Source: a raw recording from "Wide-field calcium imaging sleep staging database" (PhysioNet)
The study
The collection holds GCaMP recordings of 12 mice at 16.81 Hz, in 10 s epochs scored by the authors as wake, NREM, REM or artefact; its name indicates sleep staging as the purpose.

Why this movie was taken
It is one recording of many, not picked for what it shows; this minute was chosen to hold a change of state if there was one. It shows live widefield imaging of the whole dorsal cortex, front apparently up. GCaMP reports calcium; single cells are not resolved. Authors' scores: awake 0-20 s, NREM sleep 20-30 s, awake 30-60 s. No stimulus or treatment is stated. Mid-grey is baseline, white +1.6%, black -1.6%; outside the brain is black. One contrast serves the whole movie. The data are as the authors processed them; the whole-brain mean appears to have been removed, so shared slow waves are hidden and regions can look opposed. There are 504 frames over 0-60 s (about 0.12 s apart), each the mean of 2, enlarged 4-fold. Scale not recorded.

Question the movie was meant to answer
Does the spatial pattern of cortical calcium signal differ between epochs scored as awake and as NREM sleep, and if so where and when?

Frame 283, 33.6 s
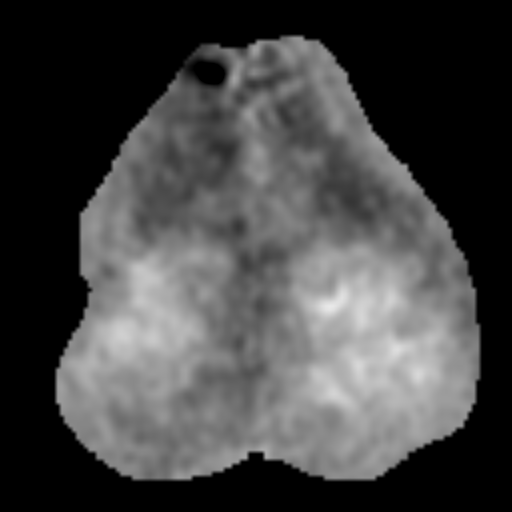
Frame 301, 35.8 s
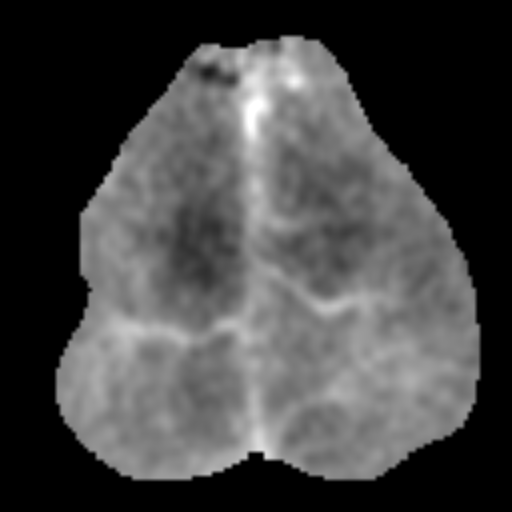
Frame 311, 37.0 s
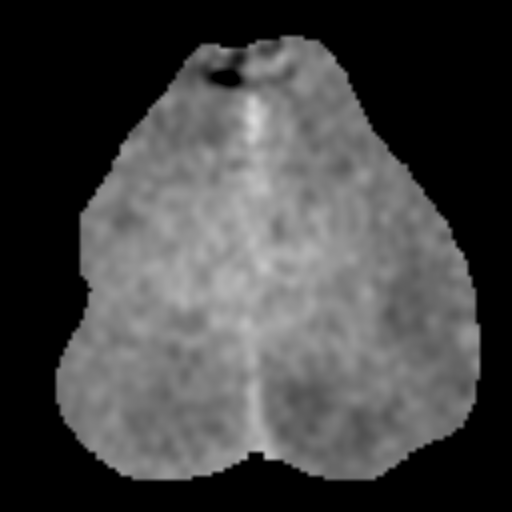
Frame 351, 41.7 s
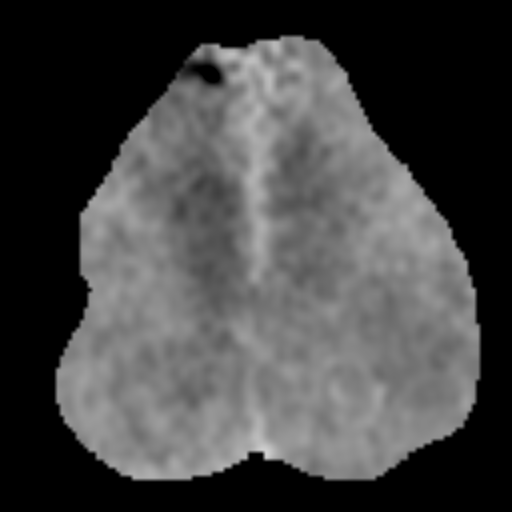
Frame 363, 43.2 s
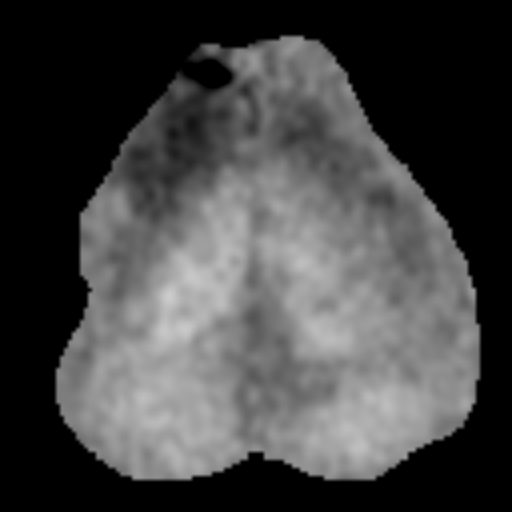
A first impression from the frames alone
A multi-stage cortical and vascular sequence appears to run twice, about 10 s apart, in scored wake. Seen: 32.4-33.6 s and 43.2-44.4 s both pass from medial sensorimotor-parietal activity with low frontal motor cortex to strong paired posterior patches with a deep bilateral frontal low. About 1.8 s later (34.1 to 35.9 s; 44.4 to 46.2 s) both arrive at nearly the same picture: paired oval lows in medial sensorimotor cortex, the same hemisphere deeper, with bright sinus and cross-cortical veins. Both end with a mild medial excess and a low visual area in the opposite hemisphere (37.0, 46.8 s). The notes describe each stage but never link the two runs. Established: quasi-periodic whole-cortex patterns and slow arousal or vasomotor cycles near 0.1 Hz occur in rodents. Inference: one repeating neural-vascular cycle, perhaps a drowsy arousal fluctuation, rather than unrelated bursts. The runs are not identical: the second contains a pause at 43.9 s, and the intervening 37.6-41.7 s differs. Two cases may be chance.

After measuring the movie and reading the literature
One front-back cortex pattern returns twice
Twice in one minute, about 10 seconds apart and while scored awake, a mouse's cortex returned for about 3 seconds to a front-low, back-high signal pattern that had just lasted 17 seconds, but two such returns are no more than slow random fluctuation could give and are not shown to be a repeating cycle or sleep.

The test that matters came out against the finding: this multi-stage cycle is not shown to repeat. Using the first episode as a template, the second matches at 0.69, but movies randomised with the same cross-spectra do as well 41% of the time, and the preceding NREM-scored stretch matches at 0.71. With the dominant spatial map removed the match falls to 0.30, while planted copies keep 0.71-0.80. Stages do not map in order, there is no ten-second rhythm, and the sequence was found in 0 of 3 other movies of this mouse.

What is seen is real but simpler. Both episodes show bright paired posterior patches, a deep bilateral frontal low and bright veins and sinus; the deepest frames correlate at 0.84-0.86, start and end at 0.4-0.6. One front-against-back map carries 62% of the variance. It is held from 13.5 to 30.1 s and returns at 33.1-36.0 and 43.7-46.2 s. A map from another recording, fc1, marks the same two episodes. Temporal order does beat shuffled frames, and the small residual match is also best at 43.1 s, so a weak shared order remains open.

I first read the map as sleep-like. Further tests weaken that. The scored-wake epoch before NREM gives nearly the same map (r=0.94) and finds the same episodes; two or more returns of this length appear in 26% of randomised movies; the map marks NREM in fc1 but not fc2 or fc8; and no tested frequency band marks sleep or the episodes in fc9. Drowsiness, movement and cause are untested, for want of EEG, EMG, pupil and behaviour.

Blood signal probably contributes. Vein contrast follows the map in fc9 and fc1 but hardly in fc2 and fc8; veins begin 0.4-0.5 s after the map in both episodes, with coincident peaks in one. Left-right differences are mostly a standing bias. Removal of the whole-brain mean forces front and back to oppose, so the posterior 'high' may be a frontal deficit. Duplicated frames and saturation are excluded.

The record reports nothing on this; the parent paper was not found. Nearest in print is front-back opposition after global regression in mouse GCaMP imaging under anaesthesia; recurring cortex-wide patterns are also known. This is one more example, from one mouse.

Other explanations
1) A true repeating neural-vascular cycle near 0.1 Hz. For: spacing of about 10 s, order better than shuffles, residual match also best at 43.1 s. Against: p=0.41, no 10 s autocorrelation, unordered stage mapping, variable sinus lag, 0 of 3 other movies. About 8%; two cases cannot settle it.
2) Mainly residual haemodynamics or imperfect haemoglobin correction. For: vein contrast tracks the mode (r=0.88 fc9, 0.79 fc1), vessels are drawn as bright lines. Against: coupling weak in fc2 and fc8 (0.22, 0.30); patches are broad and the mode's half-rise precedes the veins' by 0.4-0.5 s, although vein contrast itself uses neighbouring tissue and the peaks coincide in one episode. Contribution likely; sole cause about 17%; blood channels are not available.
3) Unrelated bursts with different maps: about 5%, since the map is clearly shared; chance timing of returns of the shared map is part of the best explanation.
4) Whole-brain mean removal: it forces opposite signs, so a posterior high may be a frontal deficit. It can make the front-back look but not by itself the timing; the missing mean cannot be recovered.
5) Movement (grooming, whisking): not testable.

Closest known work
Nearest: PMC5648115 (opened, passages): mouse GCaMP/haemoglobin widefield imaging, methods resembling this dataset; after global regression, anterior-posterior correlated/anticorrelated structure at 0.4-4 Hz under ketamine/xylazine, in part explained by frontal-to-visuoparietal delta propagation and not seen awake. Same: opposed front and back poles, global regression. Differs: anaesthesia, delta band, averages; here single slow episodes in scored wake.
PMC9393715 (opened, passages): rat fMRI quasi-periodic patterns, anterior-to-posterior, described as stronger at low vigilance. Same: slow recurring whole-cortex patterns; differs in species, signal, counts.
PMC10991327 (opened, passages): mouse calcium waves recurring quasi-periodically; global regression compared. Differs: no sleep transition.
PMC11209646 (opened, passages): arousal relates negatively to frontal and positively to posterior blood signal. Differs: voltage dye, pupil, no sequence.
Left as new: only this example in one mouse of a front-back map returning briefly after a NREM-scored epoch; no new principle.

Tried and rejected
Template sliding in four Ms5 movies (14); phase-randomised, frame-shuffle, block-shuffle and reversed-template nulls (18); removing one to three leading components (18); planted copies as positive control (23); 10 s periodicity (23); power at 0.4-1, 0.5-2 and 1-3.9 Hz as a sleep mark (19, 31); maps from every epoch and surrogate counts of brief returns (31); fixed vessel lag (19, 31); left-right asymmetry as a signature (23). My own first reading, that the map is specifically sleep-like, was dropped after a check. No duplicated frames (smallest adjacent change 9.2 grey levels) and 0.2% saturated brain pixels; averaging of 2 frames and enlargement cannot create likeness 10 s apart, while choosing this minute for a state change can favour slow drifts of the mode.

